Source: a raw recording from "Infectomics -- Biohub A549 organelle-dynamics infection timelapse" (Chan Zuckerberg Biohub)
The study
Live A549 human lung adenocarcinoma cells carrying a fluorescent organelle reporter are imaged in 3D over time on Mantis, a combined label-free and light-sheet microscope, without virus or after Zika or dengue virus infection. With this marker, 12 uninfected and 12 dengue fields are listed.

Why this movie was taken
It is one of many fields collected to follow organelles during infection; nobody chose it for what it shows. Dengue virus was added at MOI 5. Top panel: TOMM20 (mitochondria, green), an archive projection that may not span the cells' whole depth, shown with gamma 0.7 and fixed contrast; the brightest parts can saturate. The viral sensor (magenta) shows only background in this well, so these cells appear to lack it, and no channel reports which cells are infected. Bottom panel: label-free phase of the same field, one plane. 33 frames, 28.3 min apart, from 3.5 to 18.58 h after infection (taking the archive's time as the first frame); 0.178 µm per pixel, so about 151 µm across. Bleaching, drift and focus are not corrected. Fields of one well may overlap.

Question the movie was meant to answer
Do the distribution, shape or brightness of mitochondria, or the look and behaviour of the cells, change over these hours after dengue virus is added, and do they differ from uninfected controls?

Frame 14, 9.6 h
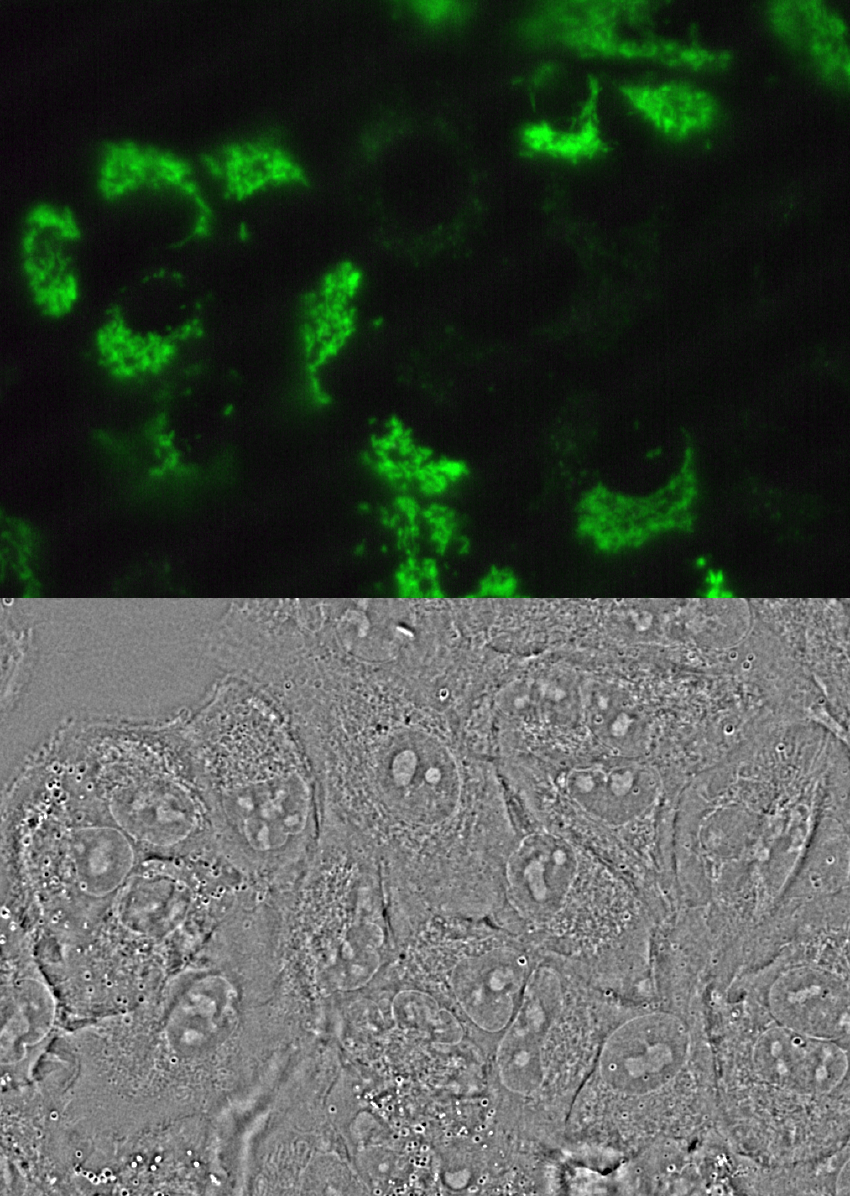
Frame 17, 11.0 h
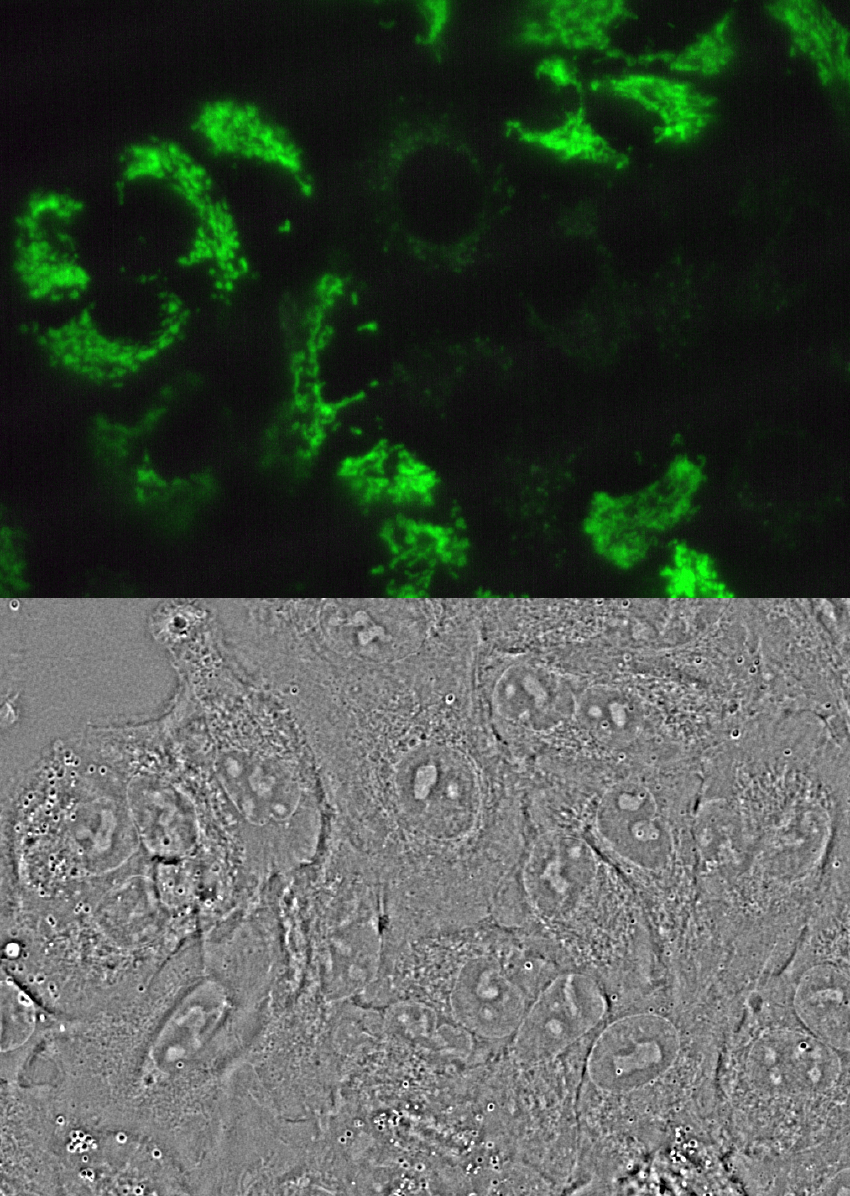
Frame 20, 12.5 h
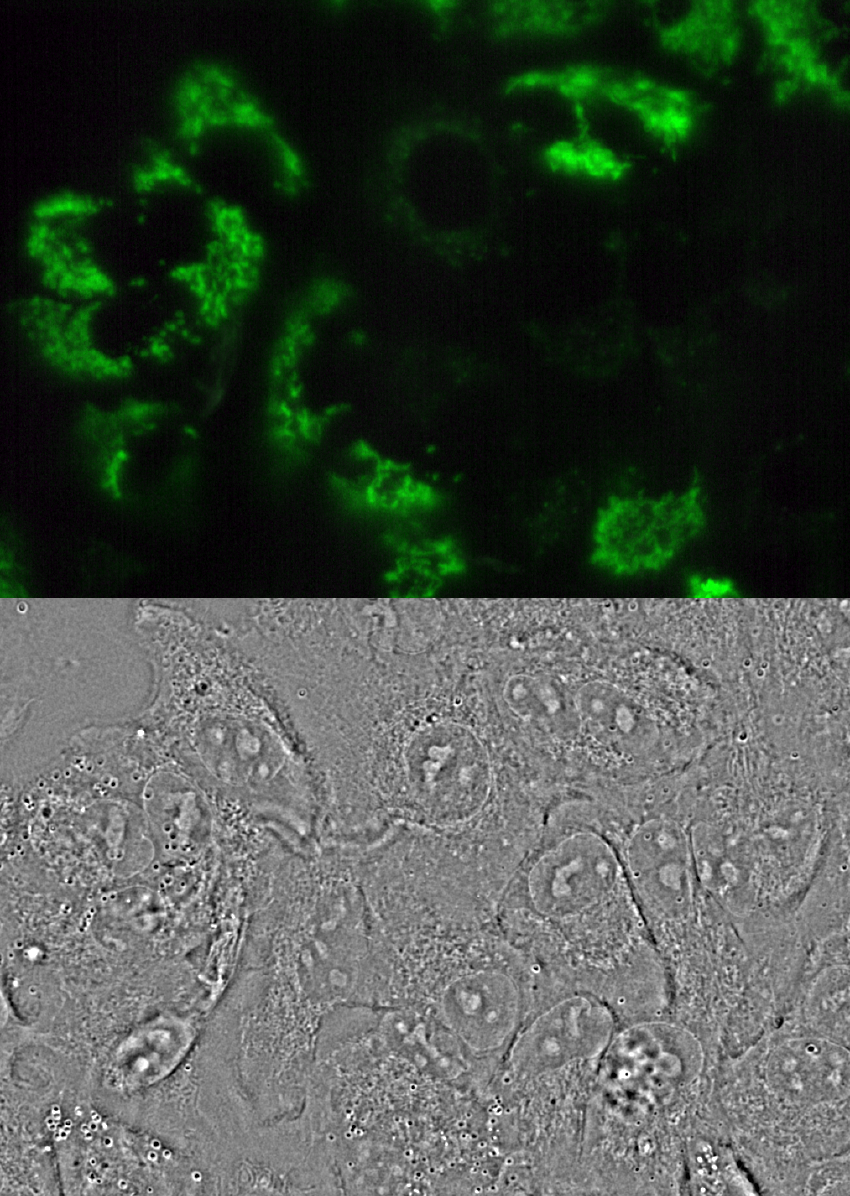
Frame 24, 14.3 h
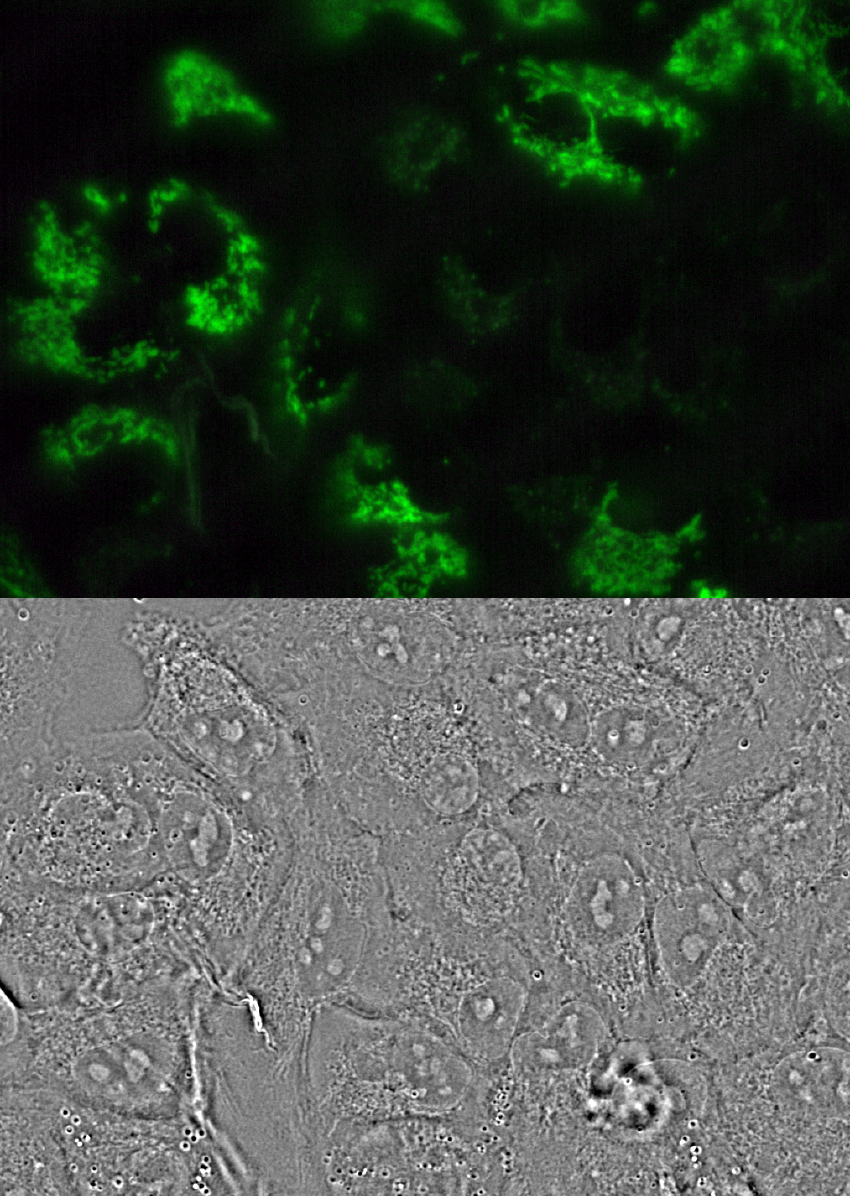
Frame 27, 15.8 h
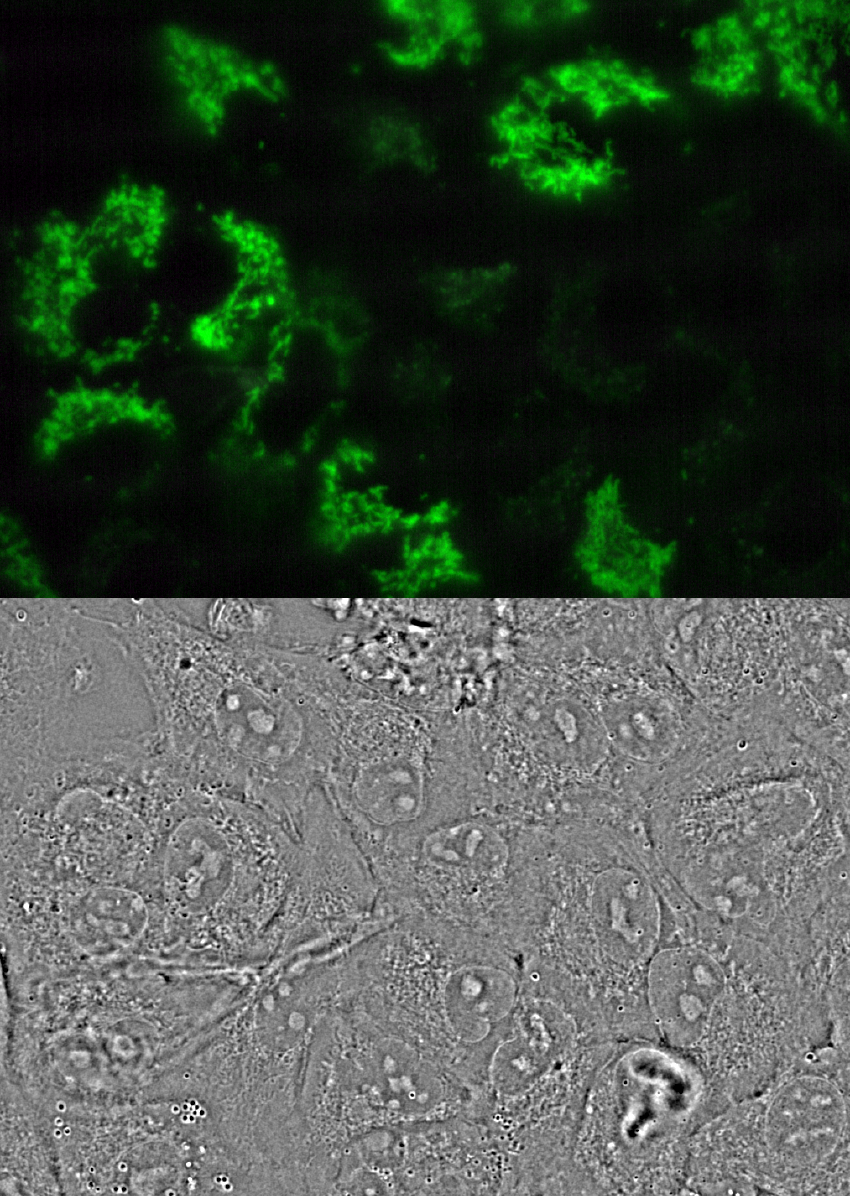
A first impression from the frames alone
Long-lived, branching folds that carry faint signal in the TOMM20 channel and swing as a unit. Seen: ridges appear from about 8.7 h, are some tens of micrometres long by 12 h, cross or branch at a node at 15.3 h, and swing upright and shrink by 17.6 h. Dim, non-mitochondrial ribbons overlie them (9.2, 11.5-12.5, 14.3-14.8 h), widening into a faint triangular sheet at 15.3 h. Established: ordinary dorsal ruffles last minutes. Several hours of persistence therefore suggests a more stable structure. Inference: cells may be hauling a pleated thin lamella, a sheet of cell-made matrix, a remnant of a retracted or dead cell, or an autofluorescent fibre. My notes call these ruffles or buckled membrane, which does not explain their lifetime or their signal well. If they are tension-bearing, their rotation would report how the group pulls on itself.

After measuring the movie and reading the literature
Faintly glowing folds over one cell group
In one field of lung cells, long folds come and go over one cell group for hours, and where they glow faintly the light shows in both colour channels, so it is probably not the mitochondrial label; what the folds are made of, and whether they pull, was not tested.

The tests that would identify these folds cannot be run here: there is no spectrum, 3D stack, stain, faster filming or recoil. The claim is therefore limited to one cell group in one field.

The ridges are real in phase. They appear at 8.7-9.6 h, mostly fade at 10.1-10.6 h and return from 11.0 h, at first elsewhere. A clear crossing at 15.3 h stays recognisable to about 17.2 h, with traced lengths up to 53 um. One unbroken structure from 8.7 h is not shown. A single phase plane could lose a ridge by height alone, and a crossing could be two ridges at different heights.

The glow is real but intermittent. It beats random placements in magenta in 11 of 27 traces, 10 of 20 frames; the other 16 traces do not show it clearly. A projection that omits some depth could cause this. Where seen, it lies on the ridge. In 6 of 6 frames measured, magenta relative to green is 0.20-0.29, against 0.002-0.004 in mitochondria. Selecting on magenta inflates the first number, but is unlikely to account for a difference of about 65-fold or more. The light is therefore probably not TOMM20. Unidentified granules overlap this range in 4 of 6 frames. Autofluorescence and scattered light remain open. The first reader's refuting condition, equal signal in all channels, is only partly met: there are two channels, and equality cannot be judged.

Do ordinary ruffles glow? In a screen of bright ridges, 2 of 28 detections here and 0 of 68 in four other movies passed the magenta threshold. This is not significant (p about 0.08), and the screen misses most frames of the known ribbon. Long ribbons were seen in 0 of 4 testable movies; a short rod in C4 cannot be colour-tested.

The swing does not track the group. The arm turns about 98 degrees anticlockwise from 14.8 to 16.2 h, later turning back 14, while two nuclear lines turn 10 and 19 degrees clockwise (hand traces, low tracking scores). Tension is untested.

A loose sheet or strand moved by cells (about 45%) and repeated tall lamellar folds (about 42%) are nearly level. The nearest opened paper describes dorsal ruffles that re-form in minutes and spiral, so renewal could imitate persistence. What is left as new is a long, intermittent, two-channel ridge of unknown material. Nothing here tests a virus effect; the record has no paper. Interest is low.

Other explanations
(1) Repeated tall ruffles or folds of overlapping lamellae, about 42%. FOR: turnover, gap at 15-16, arms beginning at cell edges, ordinary ruffles in other movies, arms without glow; thickness could add autofluorescence or scatter. AGAINST: X/Y form recognisable about 3 h; few other bright ridges glow, though that difference is not significant.
(2) Tension-bearing pleat that reports the group's rotation, about 5%. AGAINST: arm turns about 98 degrees anticlockwise, nuclear lines 10-19 clockwise. Force untested.
(3) TOMM20-labelled mitochondria or membrane, about 4%. AGAINST: ratio. A small TOMM20 share cannot be excluded.
(4) Pure imaging artefact, about 4%. Illumination stripes are straight and wide, unlike ribbons that match phase ridges. Background falls between frames 18 and 20, yet the ratio is similar before (0.28-0.29) and after (0.20-0.26).
(5) Dengue effect: not testable; one field, no infection readout, absent from the other B2 field opened.

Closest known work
Nearest opened: PMC4289068, circular dorsal ruffles on fibroblasts. Same: dorsal ridges that re-form, collide and can rotate. Different: mean period about 6 min on disk-like cells, spiral turns in 5-10 min, ring-like actin waves; the passages read mention no two-colour glow. What is left as new is only an intermittent, two-channel long ridge in A549 cells, of unknown material.
PMC11507850 (opened, passages): review of sheet-like ruffles seen in phase; passages read give no hours-long glowing case.
PMC8042924 (opened, one passage): sustained Rac1 activity sustains lamellar ruffles; supports renewal.
PMC10173786 (opened, passages): small actin protrusions at epithelial junctions; not long ridges.
PMC3741624 (not opened, abstract): stem cells pull on fibronectin fibrils; principle only.
PMC8831865 (not opened, abstract): light-sheet scattering shows matrix without label; principle only.

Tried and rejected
Results that went against or weaken the reading: 16 of 27 traces show no clear magenta glow. Fisher p about 0.08 for the ridge screen, which also reached only 2 ribbon frames of the 10 glow-positive ones; B2_001000 had two lesser detections of 2.5 and 1.7. Strict magenta segmentation found ribbons in frames 24-26 only, plus a granule cluster in frame 3 and two elongated objects in uninfected other9 frames 6 and 8, not inspected at full zoom. Colour masks were selected on magenta. Granule ratios failed in frames 3 and 9 and granule identity is assumed. Green trace contrast is contaminated by mitochondria and not used. Traces and angles are hand-drawn; nuclear tracking has low scores. Correlation of green and magenta outside mitochondria varied from 0.21 to 0.90.
PROJECTION: the single phase plane can make ridges vanish or appear by height, and a projection not covering full depth can do the same to glow; either could create the gap at 15-16 and the loss after 27. A projected crossing could be two ridges at different heights. It is unlikely to create the two-channel ribbon itself, which lies on a phase ridge. Projection type is unknown.
Folder other2, not opened through the tool, was shown in magenta by script; not counted.

